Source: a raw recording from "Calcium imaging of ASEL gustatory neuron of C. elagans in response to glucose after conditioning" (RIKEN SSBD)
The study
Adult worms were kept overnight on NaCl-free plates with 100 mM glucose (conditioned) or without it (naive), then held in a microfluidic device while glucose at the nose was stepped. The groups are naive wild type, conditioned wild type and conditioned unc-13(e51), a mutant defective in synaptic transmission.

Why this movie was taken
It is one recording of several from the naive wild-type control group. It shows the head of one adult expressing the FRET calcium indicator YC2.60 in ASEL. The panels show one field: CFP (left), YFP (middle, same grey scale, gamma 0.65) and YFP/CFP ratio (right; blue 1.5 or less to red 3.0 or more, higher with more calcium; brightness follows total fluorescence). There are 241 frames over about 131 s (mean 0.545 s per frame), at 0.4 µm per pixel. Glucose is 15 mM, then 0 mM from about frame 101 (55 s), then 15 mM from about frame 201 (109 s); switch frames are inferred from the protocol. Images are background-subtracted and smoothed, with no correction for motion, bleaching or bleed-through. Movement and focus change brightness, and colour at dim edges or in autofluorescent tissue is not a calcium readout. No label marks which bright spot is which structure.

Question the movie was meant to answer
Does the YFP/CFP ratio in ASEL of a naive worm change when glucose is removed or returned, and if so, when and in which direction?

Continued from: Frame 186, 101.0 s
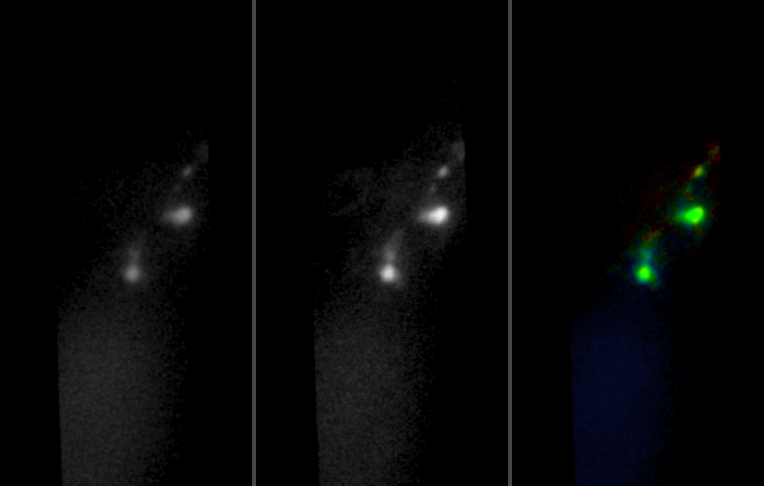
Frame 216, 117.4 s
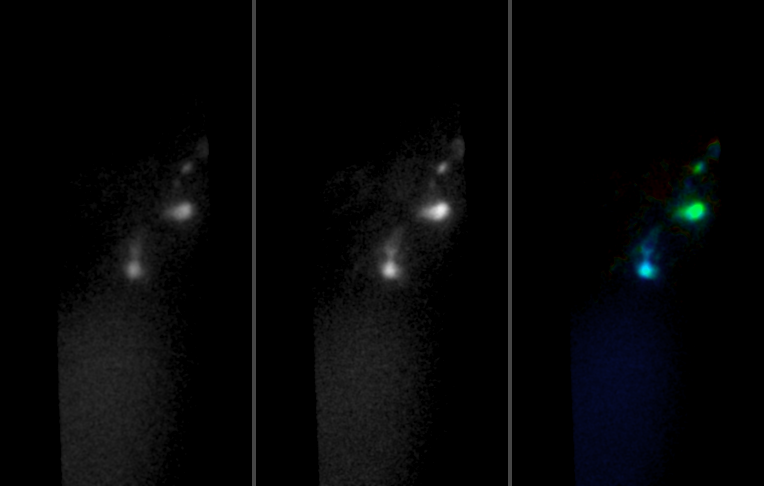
ASEL's raised calcium fades further across the expected glucose return at about 109 s, and glucose evokes no new rise. The farther body slips from roughly 2.3 to 2.1 within 2 to 3 s and to 2.0 by 106 s, before the return. It holds near 2.0 until about 111 s, then falls to about 1.85 by 117.4 s. The nearer body holds near 2.3 until about 112 s, then declines steadily, to about 2.1.

Returning glucose may end the drive that kept calcium entering, letting pumps and exchangers lower it. The nearer body fits this best: it was flat before the return and begins to fall, by about 0.25 per 10 s, within 2 to 3 s after it. The farther body's earlier fall shows that adaptation contributes. CFP recovers in both bodies as the ratio falls after 112 s, while YFP holds, so bleaching is not the cause.

The head slides about 6 µm toward the puncta's far end around 105 to 107 s, dimming both channels of the farther body, and is almost back by 117.4 s, where the ratios are lower at nearly the same position, so displacement is an unlikely cause. The split between bodies opens again, through unequal calcium clearance in one neuron or two separate cells. The strand and punctum also fall, but are dim.

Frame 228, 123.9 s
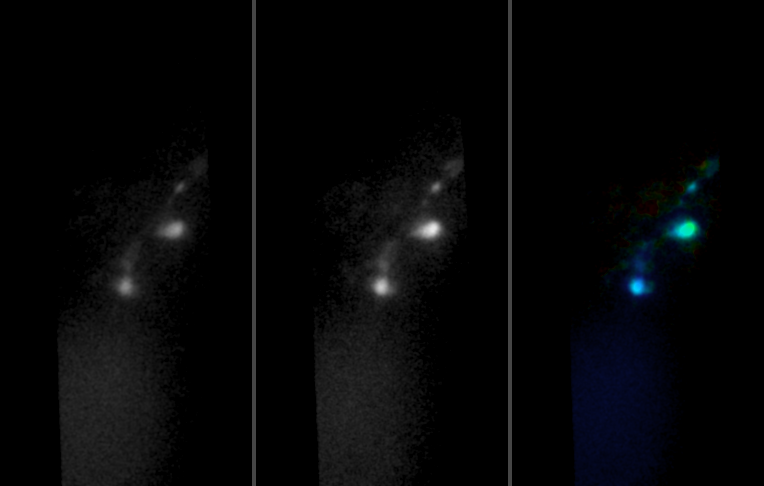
ASEL's region keeps lowering its calcium about 15 s after the expected glucose return, and the two bodies still recover unequally. The farther body eases from about 1.85 to 1.75, matching its level in the first 40 s, so its response is essentially over by about 121 s. The nearer body continues a fairly steady decline, from about 2.12 to just under 2.0, still raised above its early resting level. Pumps and exchangers are probably clearing calcium as entry wanes, through glucose return, continued adaptation or both. CFP brightens while YFP holds in the farther body, so YFP bleaching is not needed to explain its fall; in the nearer body a slight dimming of YFP could add to it.

Both declines are under way before the head slides back quickly after 122.8 s, so that slide did not start them. The dim punctum also falls, but flickers.

The strand from the farther body points toward the tapered end of the nearer body, leaving a dim gap. If the two join, both bodies would belong to one neuron, for instance a soma and a swelling of its process, but this is not resolved, and two cells lying close together could look similar.

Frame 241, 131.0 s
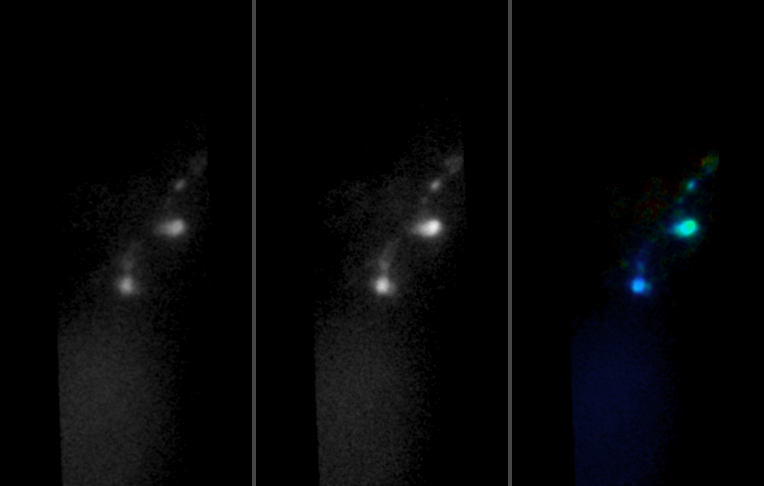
ASEL's region ends the recording with calcium nearly recovered, about 22 s after the expected glucose return, and with no new rise. The farther body settles at about 1.73, its resting level in the first 40 s. That is lower than just before glucose removal only because a small earlier rise had not fully faded then, so it need not be an overshoot. The nearer body reads slightly higher, near 2.0, while the head is displaced around 126 s, then ends at about 1.9 to 1.95, close to its level just before removal and some 0.1 above its early rest. Its remaining calcium is thus small and still easing. YFP in both bodies ends near or above its starting brightness, so bleaching has had little net effect.

The head slides back until about 125.5 s, returns by 127.7 s and then stays nearly still, without a lasting ratio change. The strand still points toward the nearer body but does not clearly join it, so one neuron or two remains open.

In this naive worm, removing glucose is followed by a large calcium rise that partly adapts, while returning it is followed only by further decline. One recording cannot show whether the drive is sensory or synaptic, or firmly which body is the ASEL soma.

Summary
ASEL is a taste neuron that reports chemicals at the nose through calcium; its response to NaCl increases is known from other work [PMC6401061]. Here two soma-sized bright bodies carry most of the YC2.60 signal. The brighter one, nearer the puncta, is probably the soma, because other recordings of the dataset show one dominant soma with smaller beads along its processes, but neither body can be named firmly. In 15 mM glucose (0 to 55 s) both rest near a ratio of 1.75 to 1.8, with a small bump near 15 s and a clearer spontaneous rise of 0.15 to 0.25 from 44.8 s that fades only partly. At 55.1 s both rise together, to about 2.4 and 2.7 by 57.3 s, then hold near 2.5 to 2.6 until about 71 s. Calcium then partly declines without glucose, probably as sensory or synaptic drive adapts and pumps and exchangers clear it. The farther body falls sooner, to about 2.1 at 89 to 95 s, then climbs again to meet the nearer one at 2.3 by 101 s. After glucose returns at about 109 s calcium only falls: by 131 s the farther body is back at about 1.73 and the nearer at about 1.9 to 1.95. The head repeatedly slides as a unit, without consistent calcium changes.

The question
Yes for removal: the ratio rises from about 1.9 between 54.6 and 55.1 s, is half-way up by 55.7 s, stays high to about 71 s, and is still raised at 101 s. CFP dims while YFP brightens, the rise starts before the head slips, and the dim surrounding tissue keeps its low ratio, supporting a real calcium rise. Three other naive worms rise at the same point of the protocol. For return, the direction is down: the nearer body, flat at 2.3 from 101 to 112 s, then falls by about 0.25 per 10 s, which suggests that returning glucose ends the drive. The farther body was already declining, so adaptation contributes and glucose's share is uncertain. The movie answers the question clearly for removal, less so for return. Switch times are inferred, the bodies are unidentified, and the main measurements are from one worm; YFP shows no net loss, so bleaching matters little.

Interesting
1. An ON cell for NaCl responds to glucose loss. Glucose might suppress ASEL, directly or through inhibitory inputs, or the cell might sense the osmotic or flow change. The rise is convincing, its cause is not. A conditioned unc-13 mutant in the dataset also rises at the switch, which favours a route that does not need normal synaptic release, at least after conditioning. Test with osmotically matched and mock switches, and with naive unc-13 and tax-4 mutants.

2. The two bodies start together but recover unequally, the farther one peaking higher and falling sooner. In the related neuron ASER, axonal calcium rises and falls faster than somatic calcium [PMC5224993], so soma and axon of one neuron are possible; two cells are not excluded. I am fairly sure of the difference, unsure of its meaning. Test with a second ASEL-specific marker and confocal stacks.

3. Both bodies rise from 44.8 s, 10 s before the step, with CFP and YFP moving in opposite directions and the head still, perhaps through spontaneous depolarisation or synaptic input. I am fairly confident that it is calcium; some other recordings also fluctuate before the step. Test with long recordings in constant glucose, a calcium-insensitive sensor, and unc-13 mutants.

